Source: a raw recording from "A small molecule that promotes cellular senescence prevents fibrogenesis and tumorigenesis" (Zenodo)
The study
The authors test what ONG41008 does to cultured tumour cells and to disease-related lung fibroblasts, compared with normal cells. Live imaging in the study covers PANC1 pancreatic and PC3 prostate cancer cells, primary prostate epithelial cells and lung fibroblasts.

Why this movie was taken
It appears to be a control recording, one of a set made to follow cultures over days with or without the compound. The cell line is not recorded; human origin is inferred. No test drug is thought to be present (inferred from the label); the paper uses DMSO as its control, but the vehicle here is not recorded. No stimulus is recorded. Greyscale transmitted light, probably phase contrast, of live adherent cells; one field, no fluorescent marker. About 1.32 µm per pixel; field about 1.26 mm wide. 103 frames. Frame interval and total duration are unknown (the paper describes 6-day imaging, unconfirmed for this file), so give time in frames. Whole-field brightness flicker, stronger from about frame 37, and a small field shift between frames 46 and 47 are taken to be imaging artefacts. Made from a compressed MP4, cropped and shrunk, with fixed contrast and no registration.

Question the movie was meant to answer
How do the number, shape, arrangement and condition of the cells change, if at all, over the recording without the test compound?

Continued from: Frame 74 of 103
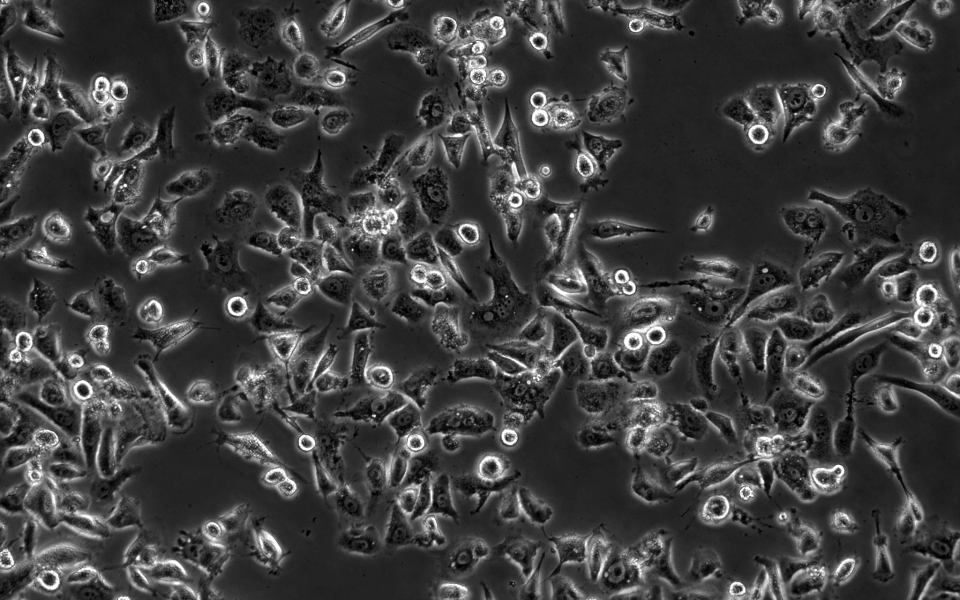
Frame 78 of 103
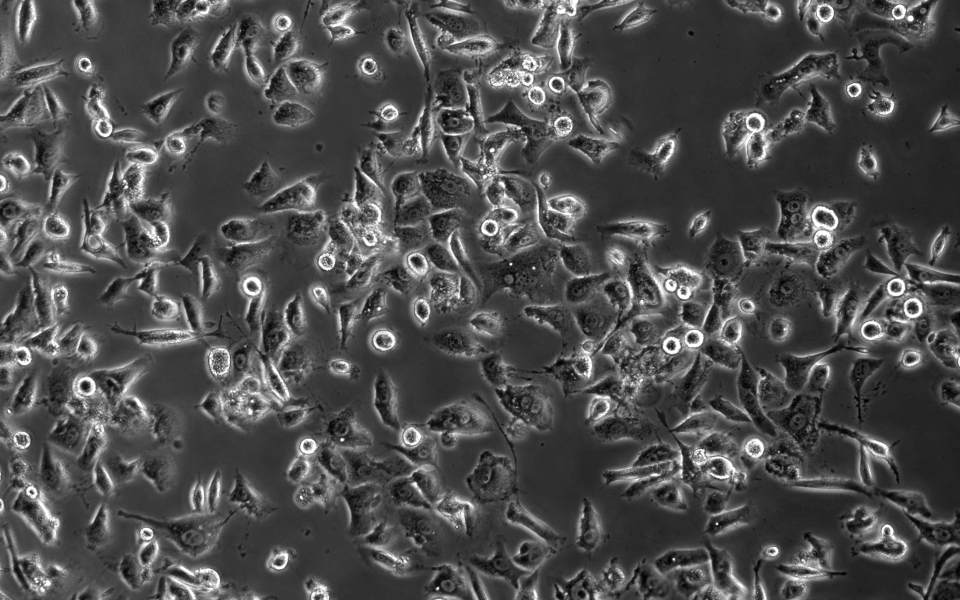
The population keeps redistributing without a clear gain in coverage, and one rounded cell seems to recover. Below the centre, a haloed ball seen in frames 74–76 loses its halo at frame 77, and a flat, ragged-edged cell with a visible nucleus occupies the same site at frame 78. That fits respreading, with protrusions gaining new adhesions, though replacement by an arriving neighbour is possible. If it is the same cell, not every rounded cell is doomed.

By contrast, the two rounded pairs right of centre stay round and together, swivelling as the spread cells around them change, which supports sticking and passive carriage over division.

The aligned spindles at the right disperse by frame 78, so that order was temporary. Nearby, a cell holding its place has its long tail reduced to scattered beads, probably as retraction fibres break. The crescent-shaped cell loses its tail and broadens into a polygon, suggesting rear release followed by spreading.

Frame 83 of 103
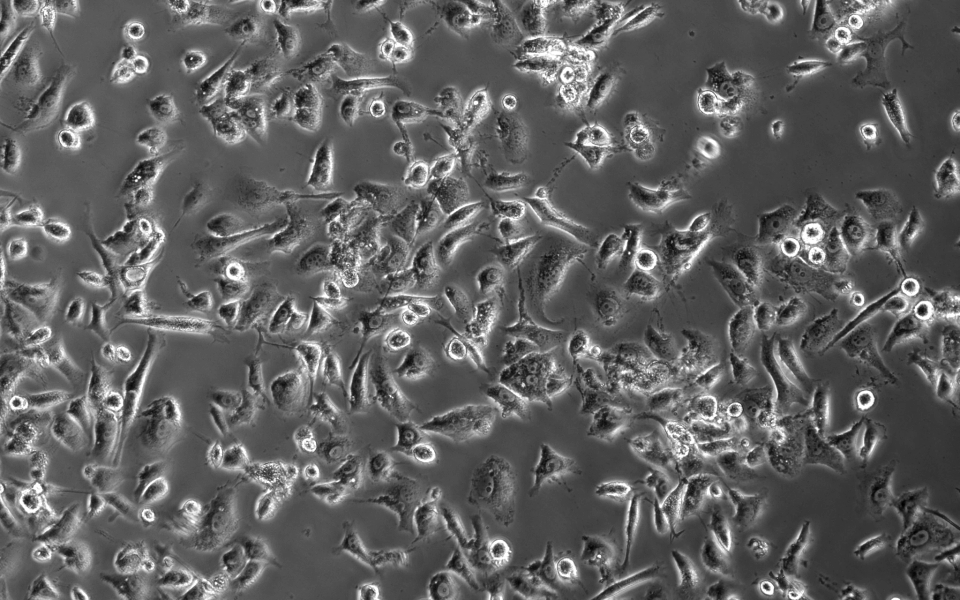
The population continues to crawl and rearrange without a clear gain in coverage, and its largest cells remodel in place. A very broad, granular cell near the centre stays within about 50 µm while it narrows into a tailed wedge by frame 80, broadens with a clear nucleus at frame 82, then curves into a crescent. Protrusion and contraction probably alternate around long-lived adhesions while smaller neighbours turn over. The ragged-edged cell below the centre also stays flat and nucleated to frame 83, so it is stably adherent, whether or not it came from the earlier ball.

In the upper right clearing, a spread cell crawls away from a rounded one, drawing a ragged, beaded strand between them from frame 81. The ball then shifts slightly after it, suggesting passive towing.

Rounded cells gather into a tight cluster at upper centre and merge with a granular mass by frame 83, probably dying cells clumping. Neither rounded pair right of centre can be followed past frame 81.

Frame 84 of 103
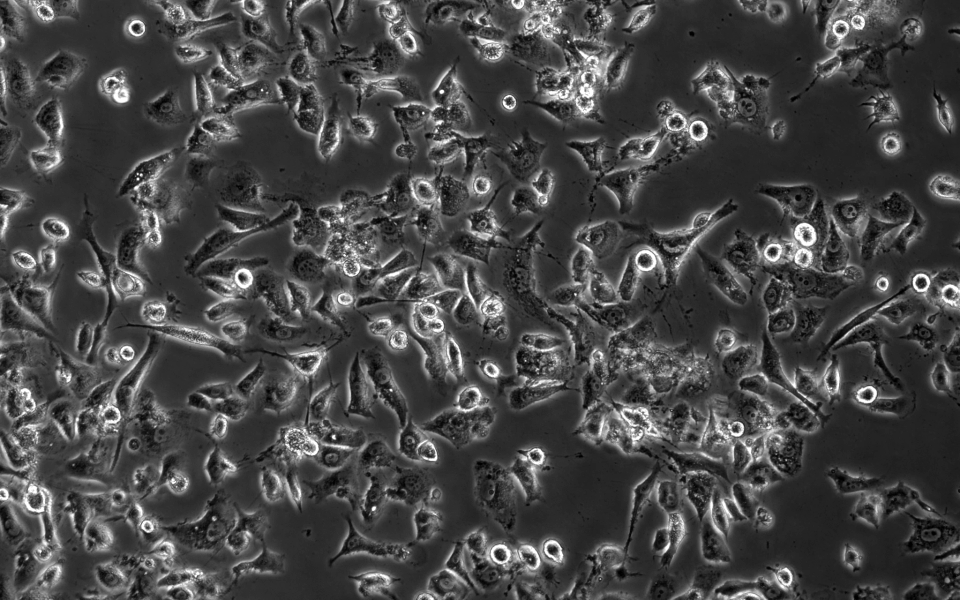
The cells keep crawling, and several large ones are now stretched between distant adhesions, with no clear gain in coverage. The broad, granular cell near the centre uncurls from its crescent into a curved band well over 100 µm long, although its lower end may overlap a neighbour. To its right, a cell recognisable by a curved internal structure keeps its site but draws out long arms; the haloed ball beside it barely moves. Protrusion probably anchors the ends while actomyosin pulls the body taut. The large, vacuolated cell below the centre also stays, but narrows as spindle neighbours press alongside.

In the upper right clearing, the beaded strand now reaches farther toward the spread cells, while a ball remains at its far end beside a second one. If it is the same ball, it did not follow, so the strand looks more like a persistent retraction trail than an effective tow line.

The clump at upper centre loosens into balls and beads, which suits dying cells breaking apart.

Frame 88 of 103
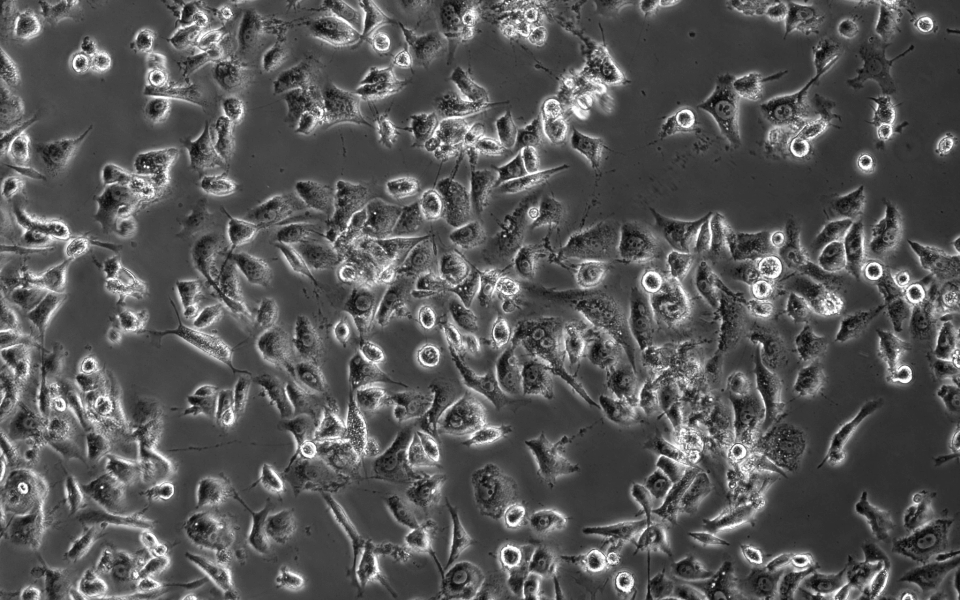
The population keeps crawling without a clear gain in coverage, and trailing attachments now break. In the upper right clearing, the beaded strand stretches at frame 85 and becomes a row of dark fragments by frames 86–87. At frame 88 the fragments are still there but faint and streaked, as if hanging loosely and swaying, so adhesive tail remnants have torn but not gone. Its two neighbouring balls separate: one stays by a small cell, while the other probably travels about 130 µm with a changing group of spread cells, supporting passive carriage without the old strand.

Rounded cells remain closely tied to spread ones. In the right-hand group, the unequal pair stays put while its flat neighbours exchange. Farther right, another ball stays against an elongated cell that appears to pivot around it, suggesting adhesion rather than division. The ball cluster at upper centre is also smeared at frame 88, as expected of a loosely anchored clump moving in the medium.

A long spindle, stretched toward a ball at frames 84–85, shortens by frame 88, probably through contraction after partial release. The large vacuolated cell below the centre holds its site but becomes more compact, so it is still anchored while remodelling.

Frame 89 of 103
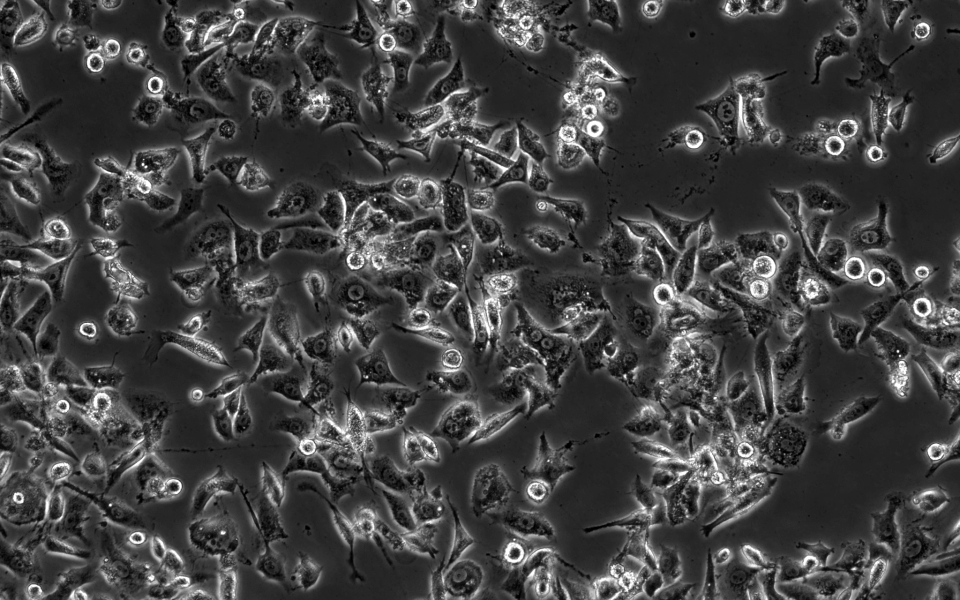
The population keeps remodelling without a clear gain in coverage, and its large anchored cells again reshape instead of travelling. The broad, granular cell near the centre, if identity holds, pulls in its long arm and widens into a polygon about 40 µm away, so released tension probably lets its lamella respread. Below it, bare substrate opens as neighbours pull back. To the right, the cell with the curved internal structure flattens, and fine parallel lines beside it suggest retraction fibres or a lamella under tension.

Rounded cells vary in fate. The unequal pair stays round and in place. Farther right, the ball held against an elongated cell seems to become a granular, blebbed body, suggesting death. At upper centre, the ragged clump resolves into separate balls, consistent with weak mutual adhesion.

The dark fragments in the upper right clearing are sharp again but lie in a different line, so the torn trail is probably still tethered at points while its loose parts drift and regroup.

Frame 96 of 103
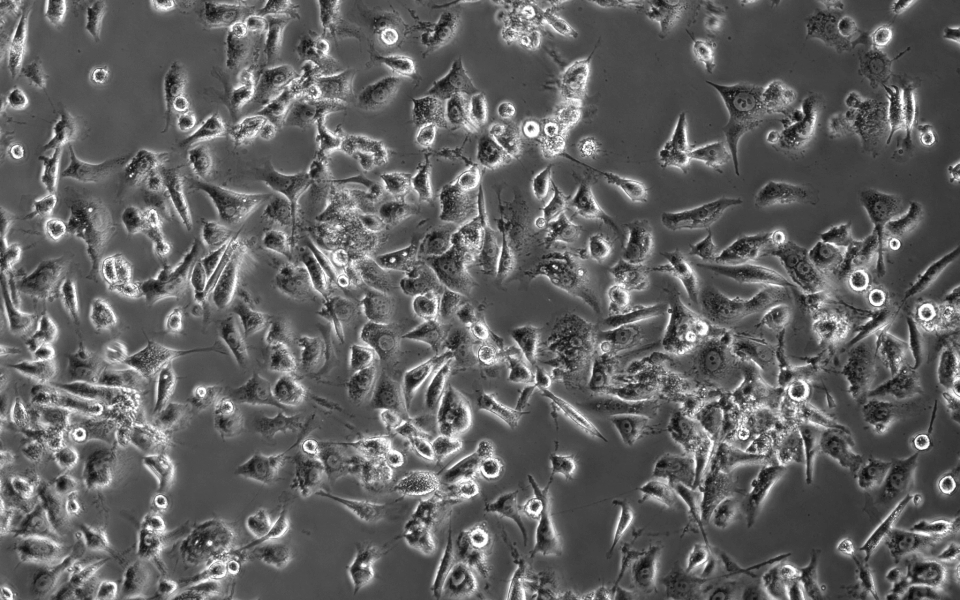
The cells keep crawling and exchanging neighbours, and coverage rises only slightly, to about 64%. Several now occupy the upper right clearing, where one broad cell with a clear nucleus pulls out long arms between distant adhesions by frames 95–96, while the upper left thins out and the lower gaps stay open. This is mainly redistribution, with no division resolved.

One long-lived rounded cell appears to die. The larger, granule-filled ball of the unequal pair in the right-hand group stays smooth-edged to frame 90, blebs at frame 91, becomes a cluster of beads at frame 92 and spreads into granular debris by frames 93–94; its smaller partner is lost in similar material by frame 94. That sequence fits blebbing and fragmentation, although no death marker is present. Two other neighbouring balls farther right stay round throughout, again arguing against mitosis.

In the lower central gap, one rounded cell stays within about 30 µm while the spread cell beside it changes from stellate to spindle-shaped. A beaded strand from this site lengthens toward a fan of spindles by frames 93–94, then thins, as expected of an adhesive tail drawn out as cells part. The upper-centre cluster has fewer distinct balls by frame 96, so some have probably dispersed, detached or fragmented.

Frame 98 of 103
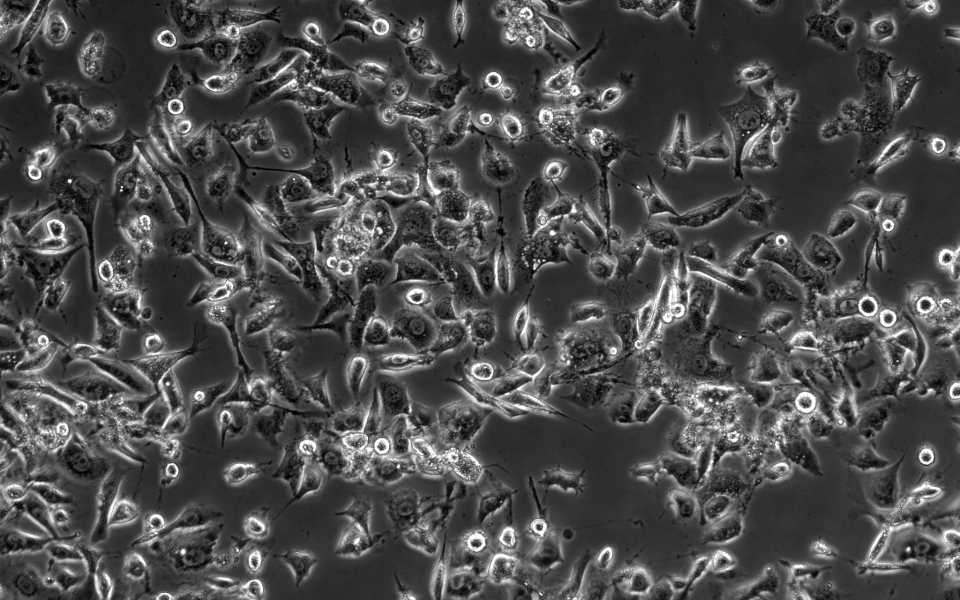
The cells keep crawling and remodelling without a clear gain in coverage. In the lower central gap, a small cell holds its site but changes from a compact, tailed body to a flat one fringed with short spikes by frame 98. Renewed spreading with filopodia is likely, though spikes can also be retraction fibres. Above it, an elongated cell and a long spindle draw closer and overlap lengthwise by frame 98, more likely through chance convergence or mutual guidance than division. Cells on the far side pull back, so bare substrate widens below them.

The rounded cell beside the upright dark strand stays round and in place, while the spread cell beneath it shortens; the strand outlasts that change, as a firmly anchored tail would. The broad granular cell above also keeps its site. At upper left, a granular cell now adjoins a large, pale, thin-edged bubble, possibly membrane ballooning in a dying cell, but a single frame cannot exclude a thin lamella. The darker field makes nuclei clearer, so it does not itself show flattening.

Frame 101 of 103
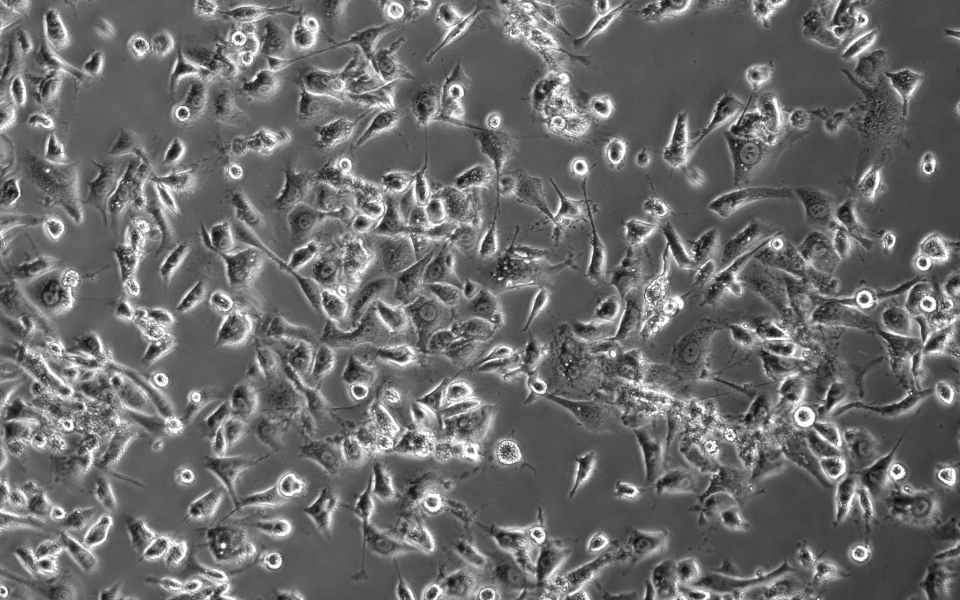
The cells keep crawling and exchanging neighbours without a clear gain in coverage, and one granular cell shows that it is still motile. At the end of the clump bordering the lower central gap, a vesicle-packed body, oval at frame 98 and rounder at frame 99, stretches at frame 100 and sends thin processes onto bare substrate. At frame 101 a similarly granular round cell lies alone in the gap, about 60 µm from the first position. If it is the same cell, it probably extended, released its rear attachment and contracted. I have often read granularity as dying, but here it may instead reflect stress or a heavy vesicle load.

In the gap, the small spiky cell becomes a spindle after drifting only about 30 µm, supporting filopodial spreading followed by polarization.

The balls at upper centre gather again into a granular mass, so these weak clusters are reversible. A large round cell at the right stays round in place, with no sign of division.

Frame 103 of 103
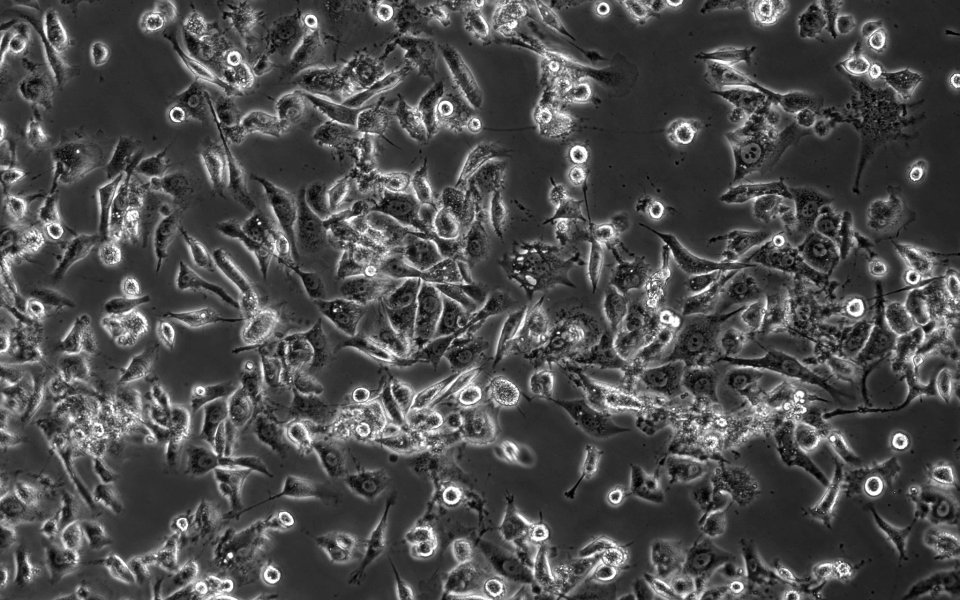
The population ends the recording viable and motile, with no clear gain in coverage since the last note. The vesicle-packed cell in the lower central gap, if identity holds, stretches into a tailed spindle at frame 102, then rounds again about 80 µm away against the clump's edge. Repeated extension and contraction support crawling, so granularity alone does not mark death.

The large round cell at the right, still smooth at frame 101, gives way to a cluster of small bright beads that persists at frame 103. That suggests blebbing and fragmentation, although it may have moved and left debris exposed. At the left group's edge, long arched cells hold through frame 102, then give way to compact ones, probably by releasing and contracting.

Across the movie, the cells crowded early, rounded and slowed abruptly near frame 47, then respread while some died. Coverage ends near 63%, above the 51% just before the rounding, so the culture kept filling slowly, although granular clumps inflate that figure. Without a resolved division, the share due to proliferation remains unproven.

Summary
These adherent cells crawl individually. Actin protrusion and substrate adhesion probably pull the front forward, while actomyosin contraction draws out slow-releasing tails; cell–cell contacts are weak and short-lived. At frame 1 the culture is sparse, with compact, slow cells and many haloed balls covering about 25% of the substrate. By frame 14 the central island has split, and by frame 46 spindle and stellate cells form a loose band and cover about 51%. At frame 47 most cells abruptly retract into ovals or balls, coinciding with a field shift; coverage sinks to 41% by frames 51–52 and movement drops to the pace of the first frames. A handling disturbance is my best guess. Protrusion resumes by about frame 55, and elongated shapes and motility are largely restored by frames 60–66. Coverage then creeps up, from about 54% at frame 66 to 63–65% near the end, while gaps persist and cells gather into uneven, partly granular masses. Rounding is not one state: some cells round and respread repeatedly, some ride on crawling neighbours, and others bleb into beads and probably die.

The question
The movie answers partly. Coverage roughly doubles by frame 46, is set back by the rounding, and afterwards rises modestly; clumping makes late cell numbers uncertain. Spreading explains part of the early rise, but when the cells are compact again at frames 50–52 they still cover about 1.6 times the area at frames 1–3, so cell number probably rose. Proliferation is likely, yet no division was resolved and immigration is not excluded. Shape changes from compact to spindle and stellate, reverses at frame 47, and recovers by frames 60–66. Arrangement changes from scattered islands to a shifting, clumped band with gaps. Most cells remain spread or motile, with some death. Unknown cell line, vehicle and timing, and no treated movie here, prevent growth rates or a drug comparison.

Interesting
1. Synchronous rounding at frame 47 comes with slowing, and both recover over some 13–19 frames. The culture then resembles the start of the recording, which could mean the same kind of handling: cooling or medium exchange. Partial loss of adhesion alone can trigger ROCK-dependent rounding in HeLa cells (PMC10165398). I am confident of the rounding and slowing, not the cause. Check acquisition logs and sister wells, then repeat cooling or medium exchange while imaging actin and paxillin.

2. Rounded cells have different fates. An isolated cell at upper right alternates between round and flat in frames 1–22, a large ball below the centre appears to spread at frames 77–78, and a vesicle-packed cell alternates spindle and ball shapes near the end. Others become beads: the larger ball of a right-hand pair at frames 91–94, and a ball beside a large left-central cell from frame 68. The nested rings at frames 65–66 came apart at frame 67, so overlap, not engulfment, is likelier. Pairs can form by two balls meeting. A death dye, a cell-cycle reporter and ROCK inhibition would separate contraction, mitosis and death.

3. Crowding ends in granular clumps (frames 88 and 103) while bare substrate persists. Cells may adhere to one another or to dying cells and debris, or the substrate may be uneven. I am fairly sure of the pattern, unsure of the cause. Annexin V or caspase reporters, EdU, cadherin staining and uniformly coated dishes would separate death, proliferation, adhesion and substrate effects.

